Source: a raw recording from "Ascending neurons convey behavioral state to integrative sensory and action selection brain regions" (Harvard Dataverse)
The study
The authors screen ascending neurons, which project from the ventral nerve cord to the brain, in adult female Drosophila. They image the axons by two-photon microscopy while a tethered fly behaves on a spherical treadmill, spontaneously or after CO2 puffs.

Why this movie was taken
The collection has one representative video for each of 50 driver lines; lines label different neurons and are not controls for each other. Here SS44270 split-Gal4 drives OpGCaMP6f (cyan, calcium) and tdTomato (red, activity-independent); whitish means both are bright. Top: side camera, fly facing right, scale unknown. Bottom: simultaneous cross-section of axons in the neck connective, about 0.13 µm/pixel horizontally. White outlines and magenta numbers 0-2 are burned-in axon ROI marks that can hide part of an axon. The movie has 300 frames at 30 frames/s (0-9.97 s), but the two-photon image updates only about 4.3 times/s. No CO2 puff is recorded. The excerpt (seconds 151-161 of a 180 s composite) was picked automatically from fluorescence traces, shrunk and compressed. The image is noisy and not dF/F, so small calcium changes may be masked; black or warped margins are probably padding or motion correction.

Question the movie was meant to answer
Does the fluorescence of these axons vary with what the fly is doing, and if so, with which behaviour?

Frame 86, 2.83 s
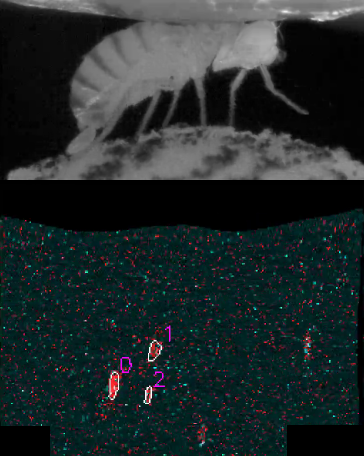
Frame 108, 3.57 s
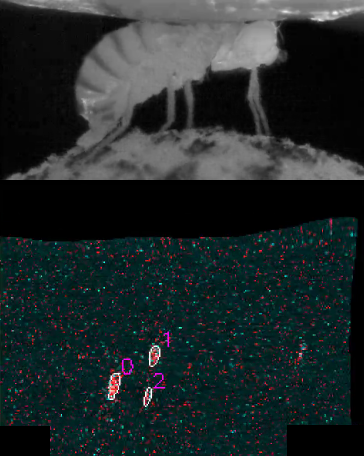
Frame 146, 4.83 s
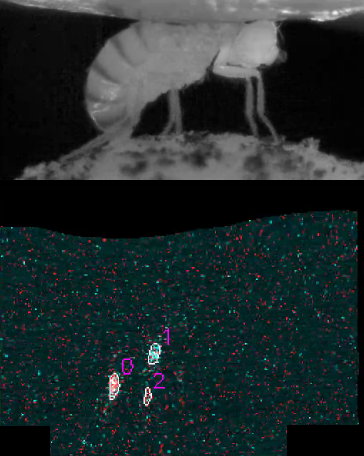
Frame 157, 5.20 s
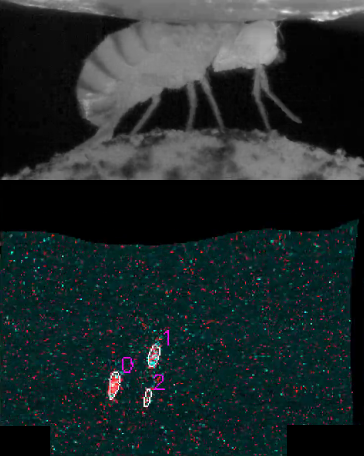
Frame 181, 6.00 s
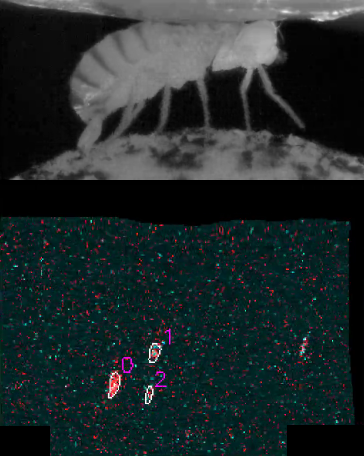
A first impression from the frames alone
Strongest calcium signal accompanies a stationary, deeply flexed abdomen with both hindlegs held behind the tip. Frames: OpGCaMP6f in axons 0 and 1 is richest from about 4.0 to 5.1 s. During this time the fly makes no net forward progress, the abdomen is drawn furthest forward and under, and both hindlegs reach back past its tip. By 5.4 s the curl has loosened, the hindlegs are forward, the fly is walking and tdTomato dominates both axons again. tdTomato falls only modestly during the peak, so tissue motion alone is an unlikely cause. The shallower curl at about 1.4-2.2 s, with the hindlegs planted in front of the tip, brought no sustained rise. Inference: the axons may report hindleg pressing or rubbing at the genital region, a threshold depth of abdominal flexion, or the combined motor act, rather than locomotion. This is one episode with several coinciding variables.

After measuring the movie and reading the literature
Nerve signal peaks in one belly-curled, leg-stretched episode
In one fly, two nerve fibres running to the brain signalled most strongly in a single episode of abdominal curling, hindleg stretching and ball jerking, but they also signalled in 9 of 14 walking samples and in 0 of 2 samples of a later, slightly shallower curl, so what they report remains unresolved.

What the claim needs and lacks comes first. It needs several deep curls, curls with and without pushing, behaviour labels and other flies of this line. None can be tested here: there is one deep episode in one fly, and the four other movies opened are different lines. The one within-clip repeat, a later and slightly shallower curl with hindlegs behind the tip, came out against the claim: 0 of 2 updates were high.

The brightening itself is real. Green fluorescence rises from 29 to 114 in axon 0 and 28 to 104 in axon 1 between rest and 4.0-5.1 s; non-axon patches vary with an SD of 2.7. All 7 updates of the curl episode from 3.5 to 5.1 s are above the resting range in both axons. The abdomen is furthest forward then, with hindlegs stretched back.

The fly is not stationary, however. It makes little forward progress but the ball jerks to and fro, at 0.91 rad/s against 0.08 during a still period. During stillness 0 of 5 updates are high. Nor is locomotion excluded: 9 of 14 walking updates are high, and 11 of all 18 high updates occur without a curl. At 6.8 s axon 1 exceeds 3 of its 5 peak values with an ordinary posture.

Equally, movement in general does not explain the peak. Five of 14 walking updates are not high. With the ball moving but no forward progress and no curl, 0 of 4 are high. Ball speed alone explains 7-12% of the variance, curl 45-48%, and curl plus forward rotation 66-71%. These fits are in-sample and dominated by one episode. Of four backward ball reversals, the two without a curl gave no clear rise, which counts against simple pushing.

My reading is therefore a walking-related signal plus a larger signal during a combined act of curl, hindleg extension and ball jerking, about 60% likely. Timing is seen; which component matters, and whether the legs push the ball, are untested.

Could the data preparation have produced it? The window was picked from fluorescence traces, which favours clips with a large transient and makes coincidence with some behaviour likely. Compression, display mixing and registration may enlarge the ratio, since tdTomato falls while green rises. They are unlikely to create a 3-4 fold green rise in two axons. Slow calcium decay and 4.3 Hz sampling blur which act came first.

The nearest opened paper shows moonwalker ascending neurons active when flies push down on the ball. The source paper reports walking and resting encoding across the population and probably plots this recording in its supplement, not available here. Only a possible abdomen/hindleg-linked component would be new, and its evidence is one episode.

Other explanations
Overlapping candidates for the extra component. 
1. Pushing with rearward hindlegs. For: extended hindlegs on the ball and to-and-fro rotation. Against: of 4 backward ball reversals, the 2 outside the curl gave no clear rise (7.50 s: 0.47/0.71 after; 9.1 s: 0.21/0.36 after, falling). No force or behaviour label. 
2. Abdominal flexion, graded or threshold. For: best single regressor (R2 0.45/0.48; rear-edge r 0.66, exceeding all circular shifts, max 0.51). Against: 11 of 18 high updates had no curl; later curl 0 of 2. A threshold above about 82 px remains possible. About 20% as the sole extra driver. 
3. Hindleg rubbing or contact with the tip. For: legs lie beside the tip. Against: little cyclic rubbing at frames 110-150; repeated rearward hindleg movement at 285-300 with low signal. Contact unresolved in one view. About 10%. 
4. Slow arousal or effort state from about 3 s to 9 s. For: elevated through different behaviours. Against: clear dips at 5.6-6.3 s. About 10%. 
5. Motion, registration or display artefact alone, about 5%. For: red falls. Against: 3-4 fold green rise in both axons.

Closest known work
Nearest opened: PMC6197219: dorsal moonwalker ascending neurons fire with rapid bimodal anterior-posterior ball rotations when all six legs push down; left/right r 0.96. Same: ascending axons that co-vary and peak with extended legs and to-and-fro ball motion. Differs: other line; here the forelegs step, the fit attributes jerks mainly to yaw, and reversals without curl gave no rise. PMC10076225 (opened): source of this movie; AN encoding of walking, resting and, in MANs, pushing. Left as new: only a possible abdomen/hindleg-linked component in SS44270. PMC12222017 (opened by keyword): AN connectome with female abdominal circuits; no SS44270 match returned. PMC10168698 (search result only): walk-related brain-wide activity.

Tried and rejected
Hole-filled ROIs failed in many updates; replaced by convex hulls, still missing 2.60 s for both axons and 3.07 s for axon 1. First ball-flow search saturated at 14 px; a wider search and a sphere fit replaced it. The sphere fit recovered 4 of 4 synthetic rotations, but real data depend on an estimated radius, level camera and one view. Post hoc r of 0.80/0.79 with forward rotation outside the curl is not evidence over the whole clip, where it is only about 0.2. Generic ball speed and backward motion were tested and not supported. Literature searches gave no direct match. Other lines viewed, not used as controls.

